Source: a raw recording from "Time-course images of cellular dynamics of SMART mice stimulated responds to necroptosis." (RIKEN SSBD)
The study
Primary peritoneal macrophages and embryonic fibroblasts from transgenic mice expressing SMART, an ECFP/Ypet FRET sensor built on an MLKL fragment, were filmed untreated or with different cell-death stimuli, some with a RIPK3 inhibitor or lacking Ripk3 or Mlkl. The collection allows sensor behaviour to be compared across these conditions.

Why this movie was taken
It is the condition combining a TAK1 inhibitor with a caspase inhibitor. Wild-type macrophages were primed for 4 h with 10 ng/mL LPS, then given 125 nM 5z-7-oxozeaenol (TAK1 inhibitor) and 20 µM zVAD (caspase inhibitor); when these were added relative to the clip is unknown. A companion file omits zVAD. Left, grey: summed CFP + FRET fluorescence. Right: FRET/CFP ratio, designed to rise with RIPK3-MLKL activation, relative to the first two frames (blue 0.8 or less, cyan 0.95, green 1.1, yellow 1.25, red 1.4 or more); too-dim pixels are grey. Widefield, 60x, 37 °C, small crop, 0.107 µm/pixel after 2x enlargement. 20 frames at a listed 5 min interval (0 to 95 min, no printed clock), excerpted from 60 frames. Hue is unreliable in dim areas and at moving edges; bleaching is uncorrected.

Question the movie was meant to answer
Do the FRET/CFP ratio, brightness and shape of the cells change under this treatment, and if so when and where?

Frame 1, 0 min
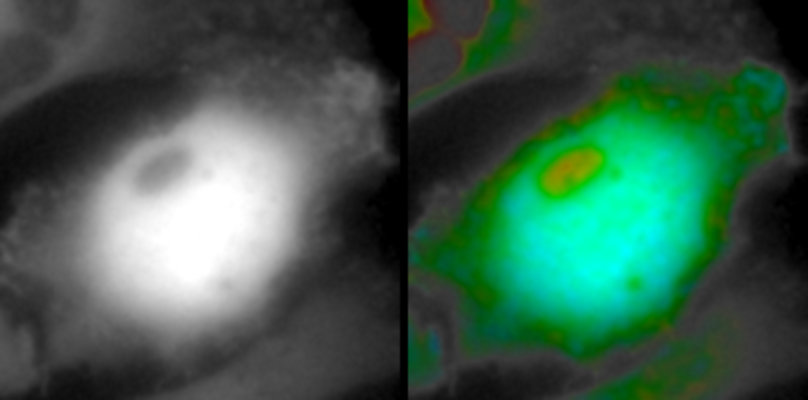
This peritoneal macrophage is being pushed toward necroptosis, but it still looks intact. In other work, LPS signals through TLR4 to switch on survival and inflammatory genes, with TAK1 helping to hold RIPK1's killing activity in check. Blocking TAK1 releases that brake, and RIPK1 can then engage caspase-8 and trigger death. Because zVAD blocks caspases, which normally also restrain RIPK1 and RIPK3, signalling should shift to RIPK3, which phosphorylates MLKL so that it oligomerises and permeabilises the plasma membrane. SMART carries an MLKL fragment between ECFP and Ypet, and its FRET/CFP ratio should rise as this pathway activates.

The central cell holds its sensor in a thick, bright cell body, so its membrane is evidently still retaining cytosolic protein. It is spread, with thin, ruffled margins reaching toward its neighbours, which are much dimmer. The dim oval near one side of the body, about 7 µm long, is probably the nucleus excluding the sensor. Cytosolic ratio sits near baseline, as expected at the reference point, so there is no sign of activation yet. The higher ratio over the oval and thin rim probably reflects weak signal or background there rather than local MLKL activation.

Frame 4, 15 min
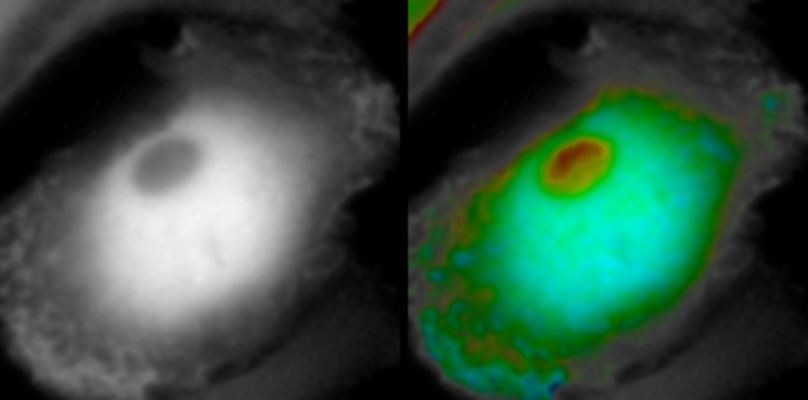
The macrophage is still alive and motile, actively remodelling its edge rather than dying. Its lamella pushes out on the side nearest the lower-left neighbour, over ground that cell has vacated, and by 15 min it carries a broad band of folded ruffles. Ruffles on the opposite margin also rise and fall. Such movements are probably driven by Rac-dependent actin assembly, which LPS promotes in other macrophage work; they need ATP and a working cortex, so membrane failure has not begun.

The cell keeps its sensor. Its summed signal drops by about a tenth only between 0 and 5 min, when haze across the whole field also clears and the nucleus sharpens, so a focus or background change explains this better than leakage or steady bleaching. From 5 to 15 min the total holds while the cell body's peak dims slightly, as expected if cytoplasm thins into the spreading lamella. The nucleus still excludes SMART.

Cytosolic FRET/CFP only fluctuates near baseline, so RIPK3-MLKL activation is not yet detectable. The ratio over the dim nucleus rises mainly by 5 min, together with that loss of haze, then holds, making it poor evidence of activation; the mottled ruffles are similarly unreliable because they move.

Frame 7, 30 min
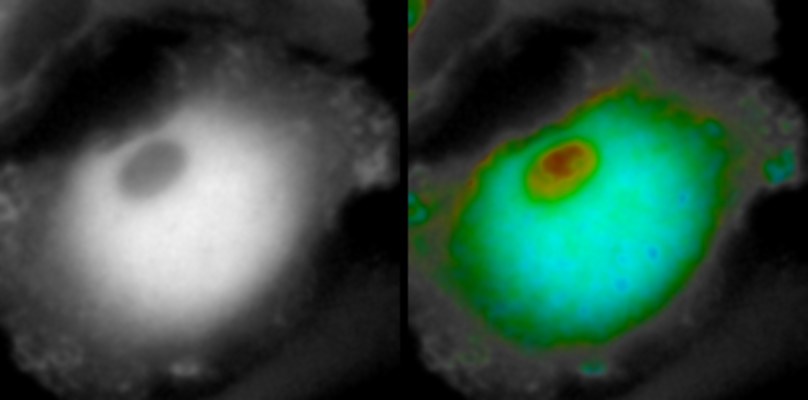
The macrophage keeps remodelling its margin, with no sign of MLKL executing death. The broad ruffled band on the lower-left side has mostly subsided by 20 min. At 25 min the neighbour there briefly returns, and the macrophage raises a bright curved fold where the two cells meet; once the neighbour has left again at 30 min, only small ring-like patches remain. The opposite margin also bears a cluster of small ring-like folds by 30 min. Ruffles that collapse and re-form elsewhere imply continuing actin turnover, perhaps guided locally by contact. The rings could be macropinocytic cups, common in activated macrophages, but small blebs would look similar at this resolution.

The bright cell body becomes rounder without enlarging: its projected area stays near 510 µm² as its long axis shortens and its short axis widens, probably as cytoplasm shifts back and forth with the lamella. Swelling is therefore not evident, although height cannot be measured. The thin skirt remains spread, and SMART is neither lost nor admitted to the nucleus, so the membrane still appears to hold.

Cytosolic FRET/CFP stays near baseline, if anything slightly lower, which uncorrected bleaching could explain. RIPK3-MLKL signalling therefore remains undetected here; the high nuclear ratio is largely unchanged and still untrustworthy.

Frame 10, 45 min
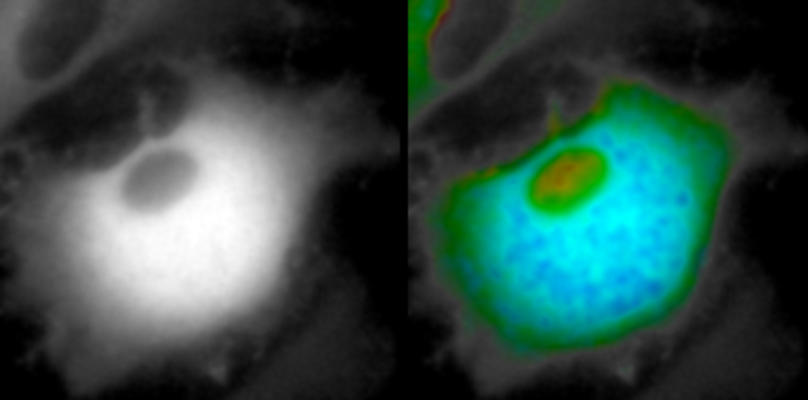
The macrophage switches from ruffling to pulling its margins in, still without sign of lysis. Ring-like folds spread along the margin away from the lower-left neighbour until 35 min, then vanish around the cell by 40 min. They leave a smoother skirt with jagged, tapering points, which persist at 45 min. Actin-driven protrusion has probably given way to contraction against remaining adhesions. Because the rings disappear without swelling, they now look more like ruffles or macropinocytic cups than necroptotic blebs. On the nuclear side, a thin, scalloped projection grows into the gap by 45 min, so some protrusion continues.

The cell body becomes more angular and, if anything, brighter, probably from cytoplasm gathering centrally; SMART is therefore being retained. The nucleus looks slightly larger, but still excludes it.

Cytosolic FRET/CFP declines progressively, opposite to the response expected from RIPK3-MLKL activation. The nuclear ratio also drops at 45 min, so faster Ypet bleaching is plausible, though a real change in sensor state cannot be excluded.

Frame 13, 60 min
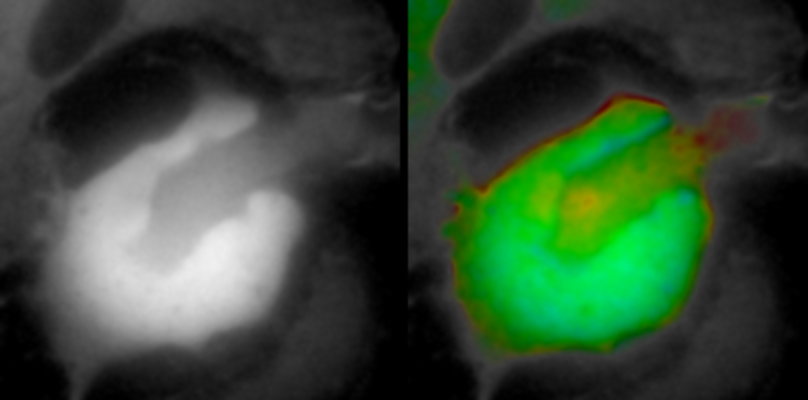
The macrophage now reorganises abruptly, and its sensor gives the first credible sign of RIPK3-MLKL signalling. Cytosolic FRET/CFP stays low at 50 min, begins rising by 55 min and is moderately above baseline across the cell body at 60 min. This reverses the earlier decline, and faster Ypet bleaching would push it the other way. However, summed fluorescence falls as the ratio rises, so background or altered thickness may contribute.

A dim, sharply bounded zone appears at the margin away from the lower-left neighbour by 50 min, reaches the nucleus by 55 min and leaves the bright cytoplasm C-shaped by 60 min. A neighbour may be pushing across or being embraced; local cytoplasmic withdrawal or a large, sensor-poor bleb is also possible. The nuclear outline becomes lost within this zone, so nuclear rupture cannot be inferred.

The skirt retracts, probably through cortical contraction. SMART dims but largely remains inside, so partial leakage is possible, while complete lysis has not occurred.

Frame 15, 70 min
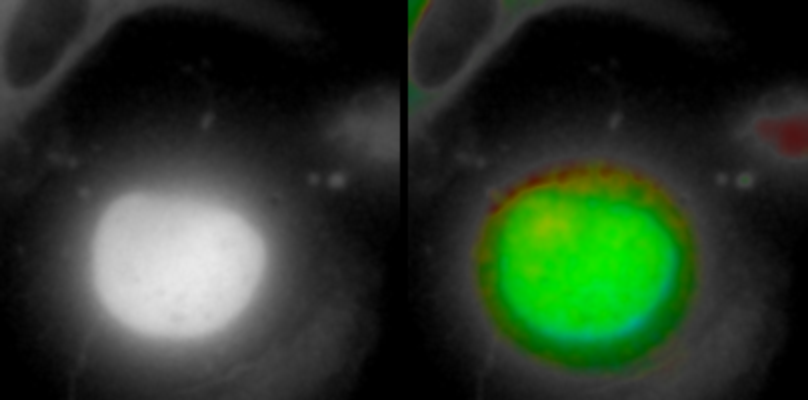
The macrophage now rounds up while SMART's ratio keeps rising, which strengthens the case for RIPK3-MLKL signalling before lysis. Across the cell body, cytosolic FRET/CFP climbs further by 65 min and edges up to about 1.1 times baseline at 70 min. This is moderate and fairly uniform, although changing thickness could still contribute; the coloured halo and edges are unreliable.

By 65 min cytoplasm flows back across most of the C-shaped gap, while a dim, probably neighbouring, cell body lies alongside and then separates. That favours a transient overlap or embrace over a bleb at 60 min. The neighbour reads a very high ratio as it leaves, but it is dim and beside this cell's glow, so it is not good evidence of activation there. The nucleus reappears as a sensor-poor patch, so it had not ruptured by 65 min.

By 70 min the last pointed extension is gone and the cell is a compact dome about 20 µm wide, probably through cortical contraction and lost adhesion. Its broad out-of-focus glow suggests a taller cell; swelling cannot be measured. Bright SMART remains inside, so gross membrane rupture has not occurred. However, the footprint shrinks by almost a third since 65 min without a matching gain in brightness, and the cell's summed signal falls by about a quarter. Some sensor may already be escaping, although light lost out of focus could also explain this.

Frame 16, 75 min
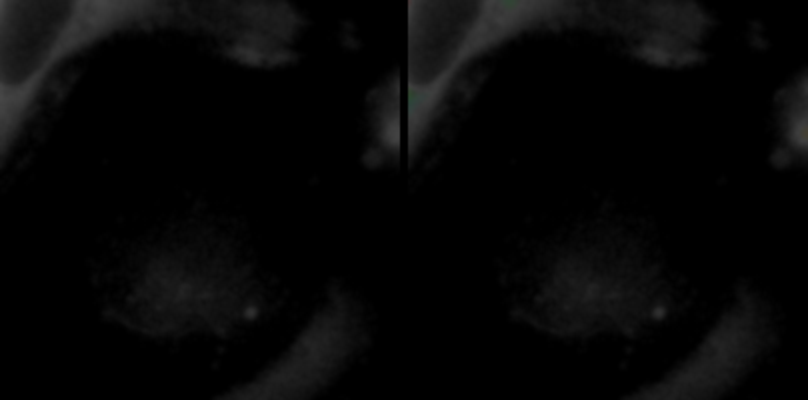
The macrophage's plasma membrane very probably gives way between 70 and 75 min, letting its soluble SMART escape. All but about 1% of the cell's fluorescence disappears within one interval, while dim neighbours remain visible, so bleaching or lost illumination cannot explain it. A faint, granular remnant lies within the dome's former footprint, with an irregular margin and a spot about 1 µm wide that may be a vesicle or debris. This fits a lysed corpse still on the substrate, although detachment leaving a residue cannot be excluded.

The order supports necroptosis: cytosolic FRET/CFP rises from about 55 min, the cell rounds up, and most sensor is lost 15–20 min later. In L929 cells SMART likewise rises before a nuclear protein is lost, whereas an uncoupler kills without raising it [PMC6203740]. The companion cell without zVAD also loses its sensor within one interval, but stays spread and shows no earlier rise, so sudden sensor loss alone would not identify necroptosis; the preceding rise is the telling feature. Activated MLKL probably permeabilises the membrane. In other work, LPS plus TAK1 inhibition can instead cause caspase-8-driven pyroptosis, but zVAD should block that. Much sensor was still inside at 70 min, so full rupture came afterwards, although slower leakage from about 55 min cannot be excluded. The remnant is too dim for a ratio, so sensor state after lysis is unknown.

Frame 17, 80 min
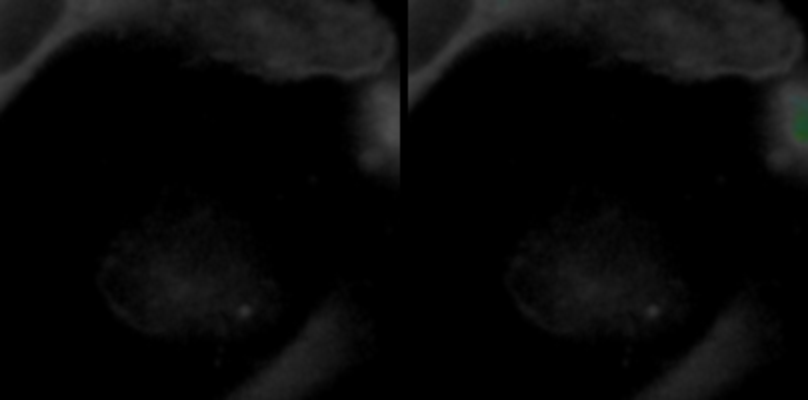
The macrophage's remains stay put and barely change, so the abrupt part of its death is over. The faint, granular remnant keeps its footprint and general brightness, and its small bright spot hardly moves; only part of its margin looks smoother. That persistence favours a lysed corpse still anchored to the substrate, with the residual signal probably trapped sensor or autofluorescence, though residue from a detached cell remains possible.

The neighbours, under the same treatment, have not lysed. The upper one withdraws its mottled fringe on one flank while a broad sheet with a bright rim spreads roughly 9 µm along its other side, probably by actin-driven protrusion, although a second cell sliding in is possible. The compact cell beyond that sheet occupies more of the view and still carries a rounded bulge, perhaps a bleb. Its core reads slightly above baseline, but no higher than similarly dim parts of the field read at the start of the movie, so it gives no evidence of activation. Lysis has thus struck one cell while those around it survive, perhaps because their RIPK3, MLKL or repair capacity differs, or because they are not on the same path.

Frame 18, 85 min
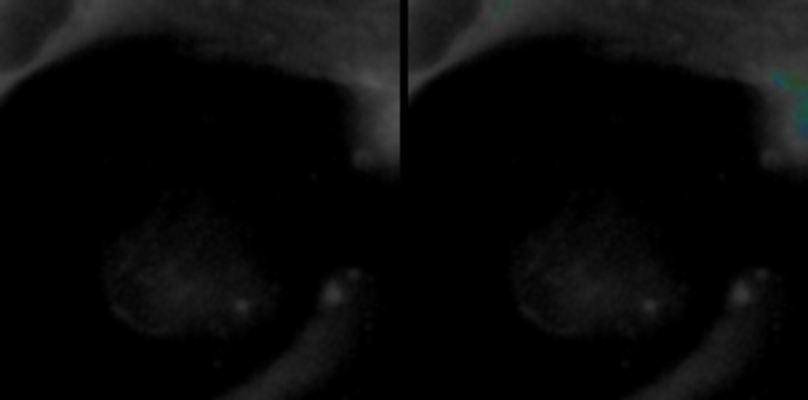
The surviving neighbours keep remodelling while the corpse stays inert. The upper neighbour's sheet spreads on until it meets the compact cell, and its bright rim is no longer distinct where their signals merge. Actin-driven protrusion probably carries it, although a second cell sliding in is still possible. Beside the corpse, the lower neighbour narrows into a curved arm and reaches about 3–4 µm further along the dead cell's flank. Its tip now carries a bright swelling about 2 µm wide and a smaller one beyond, which could be ruffles, vesicles or blebs.

The compact cell retains SMART and its rounded bulge, so it has not lysed. Its core now reads a patchy mix from below to near baseline, lower than at 80 min although equally bright, which is the opposite of what RIPK3-MLKL activation should produce. Overlap with the arriving sheet may confound this.

The remnant and its spot hold their place, which continues to favour an anchored, lysed corpse; neither neighbour has engulfed it.

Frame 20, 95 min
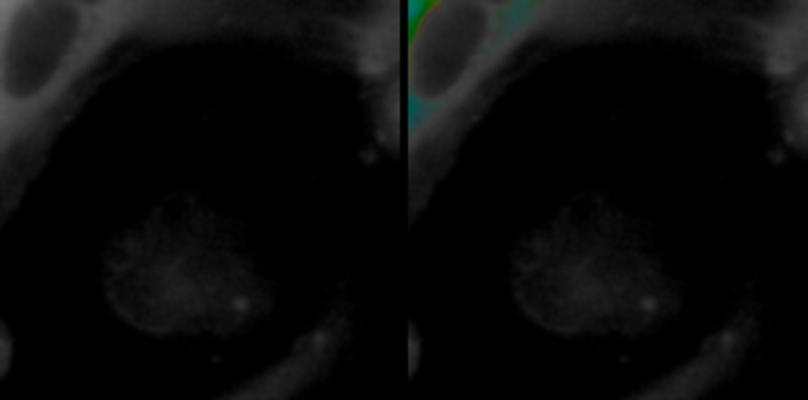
The upper neighbour is alive and probes toward the corpse, then pulls back without engulfing it. By 90 min it throws out a broad, ruffled lamella, advancing up to about 17 µm and stopping 3–4 µm short of the remnant. By 95 min it has withdrawn by as much as 8 µm, leaving a smoother, narrower skirt that still lies ahead of its 85 min edge. Such rapid extension and partial withdrawal probably reflects actin-driven protrusion followed by contraction, perhaps a response to debris, though undirected exploration is equally possible. Its nucleus, now more fully in view, sharply excludes SMART, and the nearby cytosol reads mostly below to near baseline, with higher values confined to a small area and edges; RIPK3-MLKL activation is not established.

The lower neighbour's arm retracts roughly 6 µm, and its bright tip swelling dwindles to a small spot. The compact cell dims within the cropped view, probably by moving away, since remaining structure argues against abrupt lysis.

The corpse stays anchored, with only minor rearrangement of its margin. Only the central cell has therefore shown the sequence of ratio rise, rounding and sensor loss.

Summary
TAK1 inhibition in LPS-primed macrophages frees RIPK1 to promote death, and zVAD blocks the caspases that would otherwise restrain RIPK3. In other work, RIPK3 then phosphorylates MLKL, which oligomerises and permeabilises the plasma membrane; SMART should report that pathway as a rising FRET/CFP ratio. From 0 to 30 min the central macrophage stayed spread and ruffling, with cytosolic ratio near baseline or slightly lower. Its ruffles disappeared by 40 min and its margins drew in by 45 min, while the ratio sank to about 0.94, perhaps through bleaching; the companion cell without zVAD drifts down similarly. The ratio began rising by 55 min, was moderately elevated across the cytosol at 60 min, and reached about 1.1 by 70 min. By then the cell had rounded into a compact dome. It still held much bright SMART, so gross rupture had not occurred, but its summed signal had fallen by about a third since 50 min, through early leakage or light lost out of focus. All but about 1% vanished between 70 and 75 min, very probably through membrane failure. A faint remnant stayed in place to 95 min while neighbours kept moving.

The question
The movie answers partly. In the central cell all three features change: margins withdraw at 40–45 min, cytosolic FRET/CFP rises from 55 to 70 min, the cell rounds by 70 min, and brightness declines from 55 min, then collapses by 75 min. The 30 and 70 min frames show the ratio and shape changes; 70 and 75 min bracket the sensor loss. The rise is broad across the cytosol; nuclear, edge and dim-area values cannot localise it. The companion cell without zVAD also loses its sensor within 5 min, but without rounding and with a ratio that only falls, so the rise, not the sensor loss, sets this cell apart. Only one cell completes the sequence in each clip, and neighbours here show no sustained, trustworthy rise. Drug timing is unknown, and this clip has no RIPK3-inhibited, Ripk3- or Mlkl-deficient comparison. Loss of TAK1 can also kill macrophages when caspases and RIPK3 are both blocked [PMC5462742], so death alone proves little; with the ratio rise, necroptosis is strongly suggested rather than proved.

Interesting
First, ruffling stopped about 15 min before the ratio rise was detectable. It might precede RIPK3 activity too weak for SMART to register, but the companion cell also lost its ruffles before dying without any rise, so this is more likely a general sign of a failing cell, or chance; confidence is low. Imaging an actin reporter with SMART, with and without RIPK3 inhibitor, would test the order.

Second, the cell kept most of its sensor for about 15–20 min after the ratio began rising, then lost almost all the rest within 5 min. MLKL may need to reach a threshold, or membrane repair may delay failure; slow leakage may already have begun. The lag is fairly certain here, its cause unknown. Faster imaging with a membrane-impermeant dye, and ESCRT-III depletion, could distinguish these.

Third, the upper neighbour extended up to about 17 µm toward the corpse at 90 min, then partly withdrew by 95 min without engulfing it. It might be sampling released signals or exploring at random; confidence in any response is low. Tracking many neighbours around lysed and living cells, with ATP signalling blocked, would help.

